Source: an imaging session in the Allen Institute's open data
# Somatostatin cells that take turns: some follow the picture, others the blank after it

Somatostatin (Sst) interneurons are usually drawn as one element in the cortical circuit. They pool the firing of many nearby pyramidal cells and return inhibition to their dendrites, so they should be busiest when the visual scene is strong. In this mouse, about half of the labelled cells behaved that way. Nearly a quarter responded to just one picture out of eight. Almost a fifth ran in reverse: they fell when a picture appeared, climbed while the screen was blank, and stayed quiet through most of a film.

Even the conventional half was divided. Most of these cells responded more to the second showing of a picture than to the first. Five cells in the deepest part of primary visual cortex that was imaged responded best when the picture had just changed, fluctuated together, and became active as the mouse got ready to run.

## The circuit and the experiment

Other work has established the basic wiring. Excitatory synapses onto Sst cells facilitate, growing stronger with repeated use. Sst cells inhibit pyramidal dendrites and most other interneurons, and they trade inhibition with cells that express vasoactive intestinal peptide (VIP). In visual cortex, Sst cells typically favour high contrast and VIP cells low contrast (Millman et al., 2020, eLife).

Here a six-month-old male mouse expressed the calcium indicator GCaMP6f in Sst-lineage cells. Two-photon imaging followed 39 cells about 11 times a second. Of these, 28 lay in primary visual cortex (V1), at four depths from 75 to 304 µm. The other 11 lay in the neighbouring lateromedial area (LM), at 230 and 292 µm. Six further candidates were set aside because they were no brighter than their surroundings; most appeared to be ghost images of other cells.

The mouse had been trained to lick when a repeating picture changed. On this day the spout was withdrawn and it only watched. The eight natural pictures were still fairly new, having appeared in just one earlier session. For an hour, a picture flashed for 0.25 seconds, followed by 0.5 seconds of grey. The picture changed 355 times, and 160 flashes were omitted. Five minutes of grey came before and after, and the session ended with ten showings of a 30-second film. The mouse was far from idle. It ran for 79% of the picture hour and covered about 1.5 km in the session.

All measurements below come from this one session. The mechanisms are interpretations, since no other cell class was recorded and nothing was manipulated.

## One genetic label covers three kinds of response

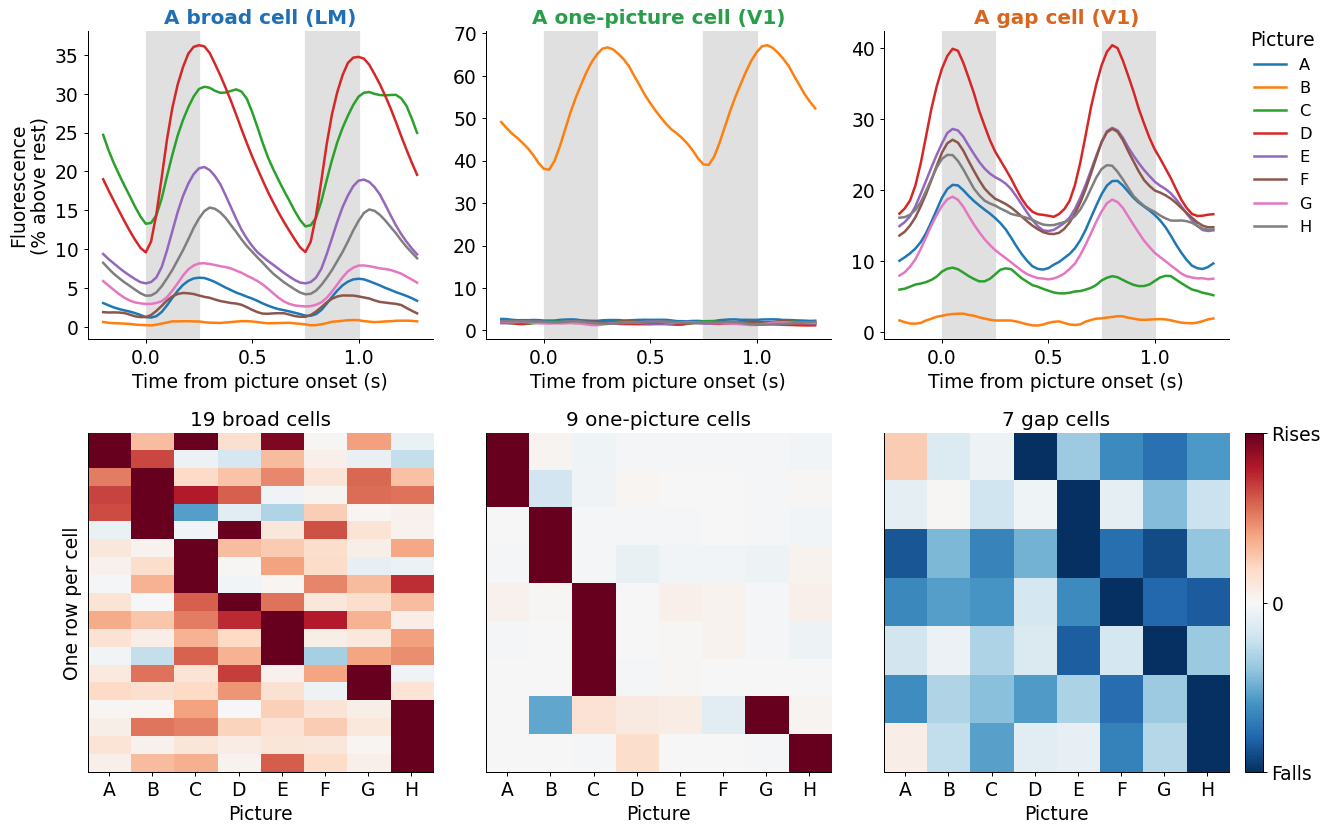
The upper panels show one cell of each kind, with shading where a picture was on the screen. The lower panels show how each cell's signal moved during each picture, scaled to its own largest change.

Nineteen cells (49%) were broad cells. They rose to a median of five of the eight pictures, and their second-best picture gave 56% of the best response. Nine (23%) were one-picture cells, whose second-best picture gave a median of only 3%. Their best response was about twice that of a broad cell, a fluorescence rise of 24% against 12%. Seven (18%) were gap cells, which fell during pictures and rose between them. The remaining four had no clear rise to any picture, although three of them responded vigorously to the film.

These were stable properties. Judged separately on alternate runs of pictures, 38 of the 39 cells fell in the same group, and no cell qualified when its timing was scrambled. The groups were unchanged when only running periods counted. All three occurred in both areas, and all three lay side by side at 75, 154 and 304 µm in V1. The boundaries could be cuts through a continuum, especially that between broad and one-picture cells. Three one-picture cells were also active in some blanks, like gap cells.

Broad tuning is what pooling many pyramidal cells should produce. A one-picture cell needs something else: a few dominant inputs that share a preference, or a high threshold that only one picture crosses. The indicator favours bursts, so these cells may also fire sparsely to other pictures without it showing. Together, the 39 cells identified the picture on 95% of held-out flashes, where chance is 12.5%.

## Gap cells fill the blank and reflect the picture before it

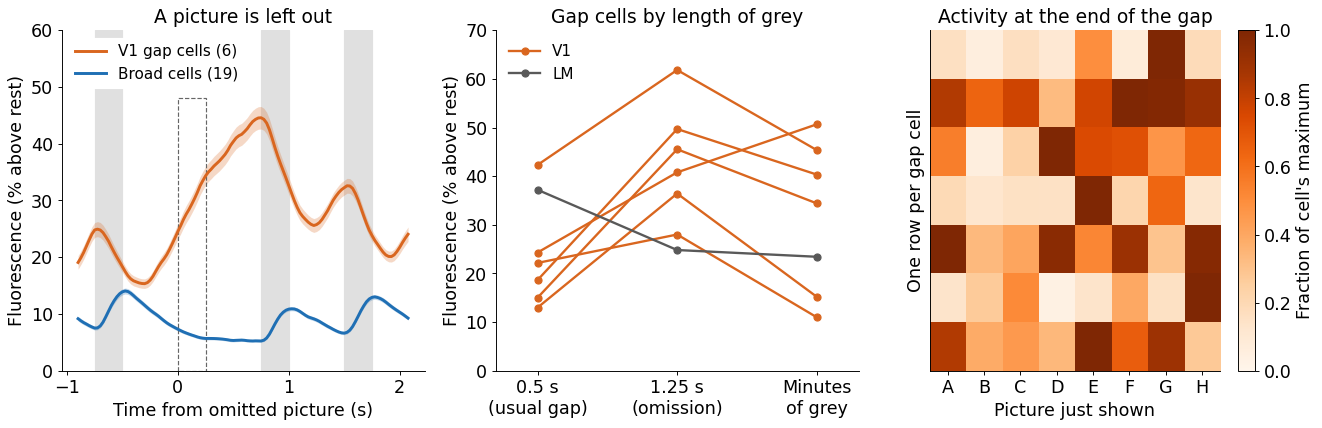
Gap cells reached their lowest point 0.3 to 0.5 seconds after a picture came on, then climbed until about the time the next one arrived. When a flash was omitted (dashed box, left), the six V1 gap cells rose further. They reached 1.3 to 3.0 times their usual end-of-gap level, while the broad cells sank. The rise persisted on omissions during which running speed held steady. The single gap cell in LM was an exception. It peaked within the ordinary gap and had fallen by a third at the end of an omission, as if responding briefly to the picture's disappearance.

VIP cells are known to ramp in this way during the same task, particularly with familiar pictures (Garrett et al., 2020, eLife). It is less expected in their supposed antagonists, and with pictures only one session old.

The ramp need not mean that the cells expect a picture. Their average climb showed no extra jump at the moment the picture was due. They were also active through minutes of plain grey, including the minutes before any picture had been shown that day. Omission activity was a median of only about 1.3 times this long-grey level, although two cells overshot it about 2.5-fold (middle panel). The mouse ran through most of the grey; when it stood still, five of the seven dropped to less than half their running level. The simplest reading is that pictures suppress cells that are otherwise active in a running mouse, and a longer blank allows fuller recovery, sometimes with a rebound. A study that varied stimulus timing likewise attributed cortical ramps to relaxation after the stimulus, and found evidence against prediction (Huang et al., 2026, Science Advances).

The blank was not the same blank to every cell (right panel). In all seven, the climb depended on which picture had just been shown, even after allowing for running and pupil size. End-of-gap activity differed 3- to 31-fold between a cell's most and least effective pictures, with a median of 8-fold. These seven cells identified the preceding picture in 44% of held-out gaps, against 21% from running and pupil alone. Some of this carries over from earlier repeats, but the climb alone gave 29%, and fading calcium cannot explain a signal that rises. More likely, each picture leaves its own pattern of lingering inhibition or of offset responses in the local network, and each gap cell samples a different part of it.

## A film separates broad cells from gap cells

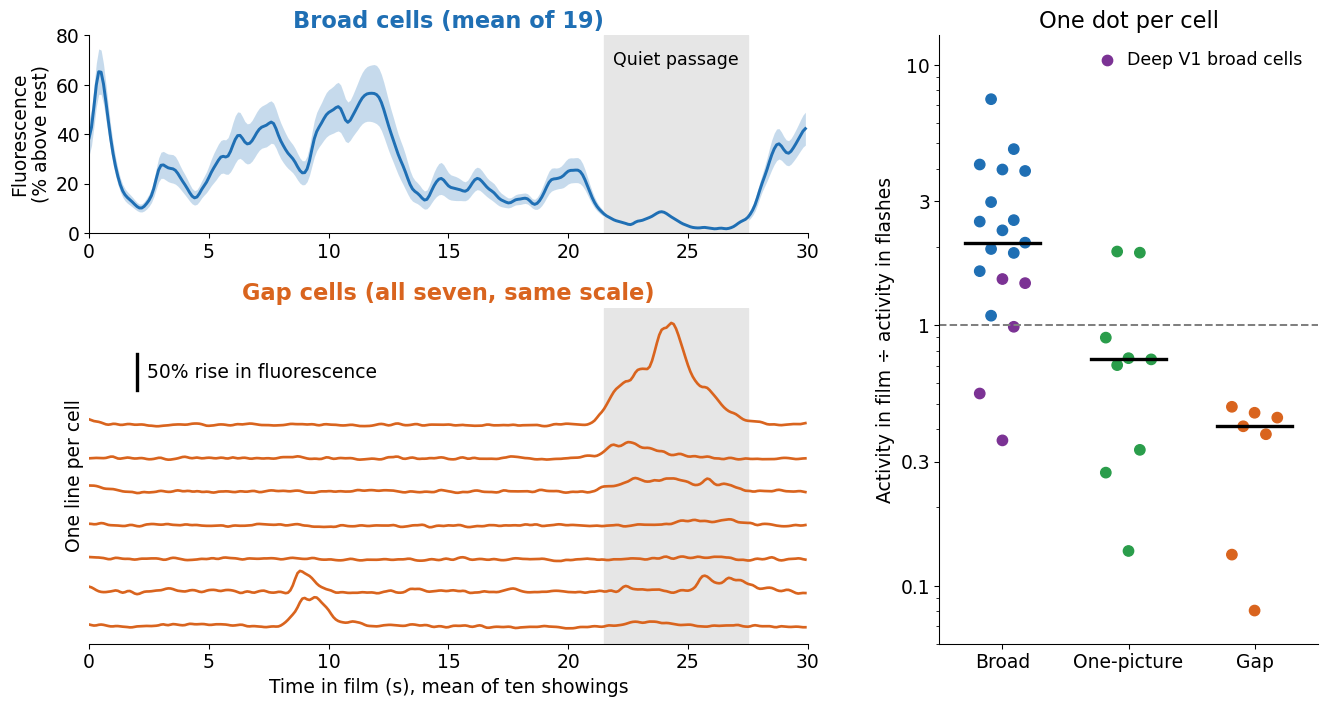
The film played no part in defining the groups, yet it pulled them apart (right panel). Broad cells were a median of 2.1 times as active during the film as during the last ten minutes of flashes, and 16 of 19 increased. The three exceptions all lay deep in V1. All seven gap cells decreased, to a median of about 0.4 times. The film has no blanks, which accounts for some of this. But in 18 of 19 broad cells, the best moment of the film also exceeded the best picture, by a median of 2.9-fold across the group. Running does not explain the preference. The mouse ran less during the film, and the ratio was 2.3 when it stood still and 2.5 when it ran. It fell from 3.0 in the first four showings to 1.5 in the rest, when the eye was often partly closed.

Broad cells disagreed about pictures but partly agreed about the film. Their picture preferences were uncorrelated on average (−0.01), whereas their film time courses correlated at 0.36, and nearly as well between V1 and LM as within an area. Between about 21.5 and 27.5 seconds (shaded), their activity fell to about a sixth of its level in the rest of the film. Here one gap cell rose 20-fold, while the median gap cell only doubled. Both groups shifted this way in all ten showings. Five gap cells peaked in this stretch, two of them barely, and the other two peaked near 9 seconds. The two groups' time courses correlated at −0.50, but only because of this one passage; outside it, the correlation was 0.1.

Selective cells stayed selective. Seven of the nine one-picture cells were less active in the film than in the flashes. The other two, along with three cells that had ignored every picture, each responded to a single passage lasting 1.4 to 2.6 seconds.

Sustained, moving input should suit facilitating synapses better than brief flashes do, which may explain the broad cells' preference. One guess is that the quiet passage drives the cortex weakly, releasing gap cells just as a grey screen does. The film's frames were not available to check this. The opposition also does not show that broad cells inhibit gap cells, since their flash-to-flash fluctuations were almost unrelated (0.03).

## Most broad cells respond more to the second flash

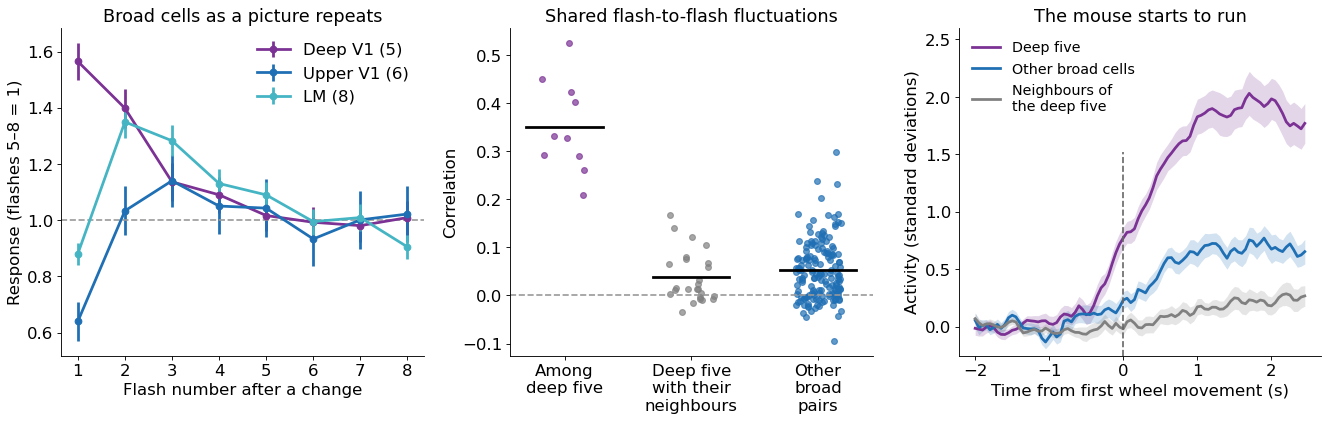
A changed picture is the event this mouse had been trained to report, but it was not the best stimulus for most broad cells (left panel). In the 14 broad cells of LM and upper V1, the second flash of a new picture evoked 1.55 times the response to the first (95% interval 1.44 to 1.68, over 257 changes). This allows for calcium left over from the previous flash. The ratio was 1.53 in LM and 1.61 in upper V1, and nine of the 14 cells showed the increase individually. In upper V1, the response started low and then stayed up. In LM, it returned close to its starting size by the sixth flash.

The boost appeared for all eight pictures and in both halves of the hour, while running speed and pupil size barely differed between the two flashes. A break in the rhythm weakened these cells. After one omission had stretched the blank from 0.5 to 1.25 seconds, the response to the returning picture was 34% smaller than before.

These cells thus respond best to a picture that has only just been shown. Short-lived facilitation at the particular synapses that a picture has used could do this. So could a brief inhibition from VIP cells whenever the sequence is broken. The indicator may exaggerate the effect, since it responds more steeply when calcium is already raised. If the boost reflects firing, inhibition from these cells peaks only after a new picture's first flash has passed.

## Five deep cells form a group of their own

All five broad cells at 304 µm in V1, probably near the top of layer 4, adapted the other way. Their first response was 1.56 times that to flashes five to eight, and their second was nearly as large. An omission did not weaken their next response. Both depressing and sensitizing Sst cells have been described in V1 (Heintz et al., 2022, Nature Communications). Here the two behaviours were largely separated by location. Depth alone is not the rule, however, because LM cells at 292 µm preferred the second flash.

The five also waxed and waned together (middle panel). Beyond what pictures, running, pupil and brain movement explained, their activity levels correlated at 0.35, although their rises to single flashes barely did (0.07). Other pairs of broad cells averaged 0.05 in activity level. The five lay 49 to 225 µm apart, yet they correlated at only 0.04 with the five other cells scattered among them at the same depth. Across V1 as a whole, sideways distance did not predict correlation. Discounting everything shared with the surrounding tissue and those neighbours lowered the coupling to 0.21, still well above the 0.03 of other broad pairs. It also persisted on the grey screen, at 0.22 to 0.25.

These cells marked the start of running (right panel). Their combined activity rose on 47 of 48 starts from rest, by 1.7 standard deviations on average, against 0.6 in the other broad cells. The rise began about 0.4 seconds before the wheel turned, with three of the five cells supplying most of this lead. By then the brain was already shifting slightly, a sign that the mouse was stirring, and the pupil was beginning to widen. Their neighbours showed no early rise, so the shift itself is unlikely to have produced the signal. The cells may follow arousal or a change of posture rather than predict movement.

A shared neuromodulatory input, perhaps reinforced by electrical synapses, could bind such a group. They could be a distinct Sst subtype, since molecular subtypes of interneurons differ in how they follow brain state (Bugeon et al., 2022, Nature). They might also not be Sst cells at all. In most cortical layers, 6 to 10% of the cells labelled in this mouse line are fast-spiking parvalbumin interneurons (Hu et al., 2013, Frontiers in Neural Circuits). Depressing responses would suit that identity, though five cells in ten would far exceed that rate. The group was recognised only after the fact, at one site, and needs confirming.

## Running strengthens both sides of the alternation

For the same pictures at the same stage of the hour, running multiplied broad-cell responses by a median of 1.9, with a reliable increase in 14 of 19 cells. One-picture cells gained 1.6-fold. The gap cells' climb through the blank grew a median of 3.9-fold, ranging from no change to more than tenfold. Running therefore did not favour the picture-driven cells over the blank-driven ones. It raised each in its own part of the cycle.

On plain grey, running changed the 14 broad cells of LM and upper V1 by no more than 2% of their resting fluorescence. They needed a picture before running had much effect. Other work finds that locomotion enhances Sst activity during visual stimulation but hardly at all in darkness (Pakan et al., 2016, eLife). On a grey screen, however, it has been reported to excite most Sst cells (Dipoppa et al., 2018, Neuron), which here fits the gap cells better than the broad ones. During pictures, extra excitation from pyramidal cells probably outweighs any extra inhibition from VIP cells.

Unexpectedly, the pictures also steered the running, although nothing was at stake. Changes had no net effect on speed. But a change to picture D sped the mouse up by 11 cm/s within a few seconds, and a change to picture B slowed it by 8 cm/s, with nearly the same values in each half of the hour. The reason is unknown. Even in passive viewing, part of a cell's apparent liking for a picture can come by way of the animal's reaction to it.

## Preferences held steady for the hour

An hour of exposure to nearly new pictures might be expected to reshape these cells. Their preferences hardly moved. Among the 28 picture-driven cells, tuning in the first and second half-hours correlated at a median of 0.97, and 26 kept the same best picture.

Response size seemed to change much more, ending at anywhere from 0.16 to 4.6 times its early value. But these changes followed each cell's resting brightness (rank correlation 0.74), as expected if slow drift carried some cells into focus and others out. Relative to resting brightness, the median response in the last 20 minutes was 1.02 times that in the first 20. Individual cells may have changed, but the population showed no net habituation.

The large changes in this circuit happened over seconds. Within one 0.75-second cycle, activity passed from broad and one-picture cells to gap cells and back. Over the first few flashes of a new picture, the emphasis moved from the deep V1 group to the cells of upper V1 and LM. If these cells inhibit different targets, which this recording cannot show, then Sst inhibition shifts from place to place as the scene changes, and some of it stays on when the screen goes blank.

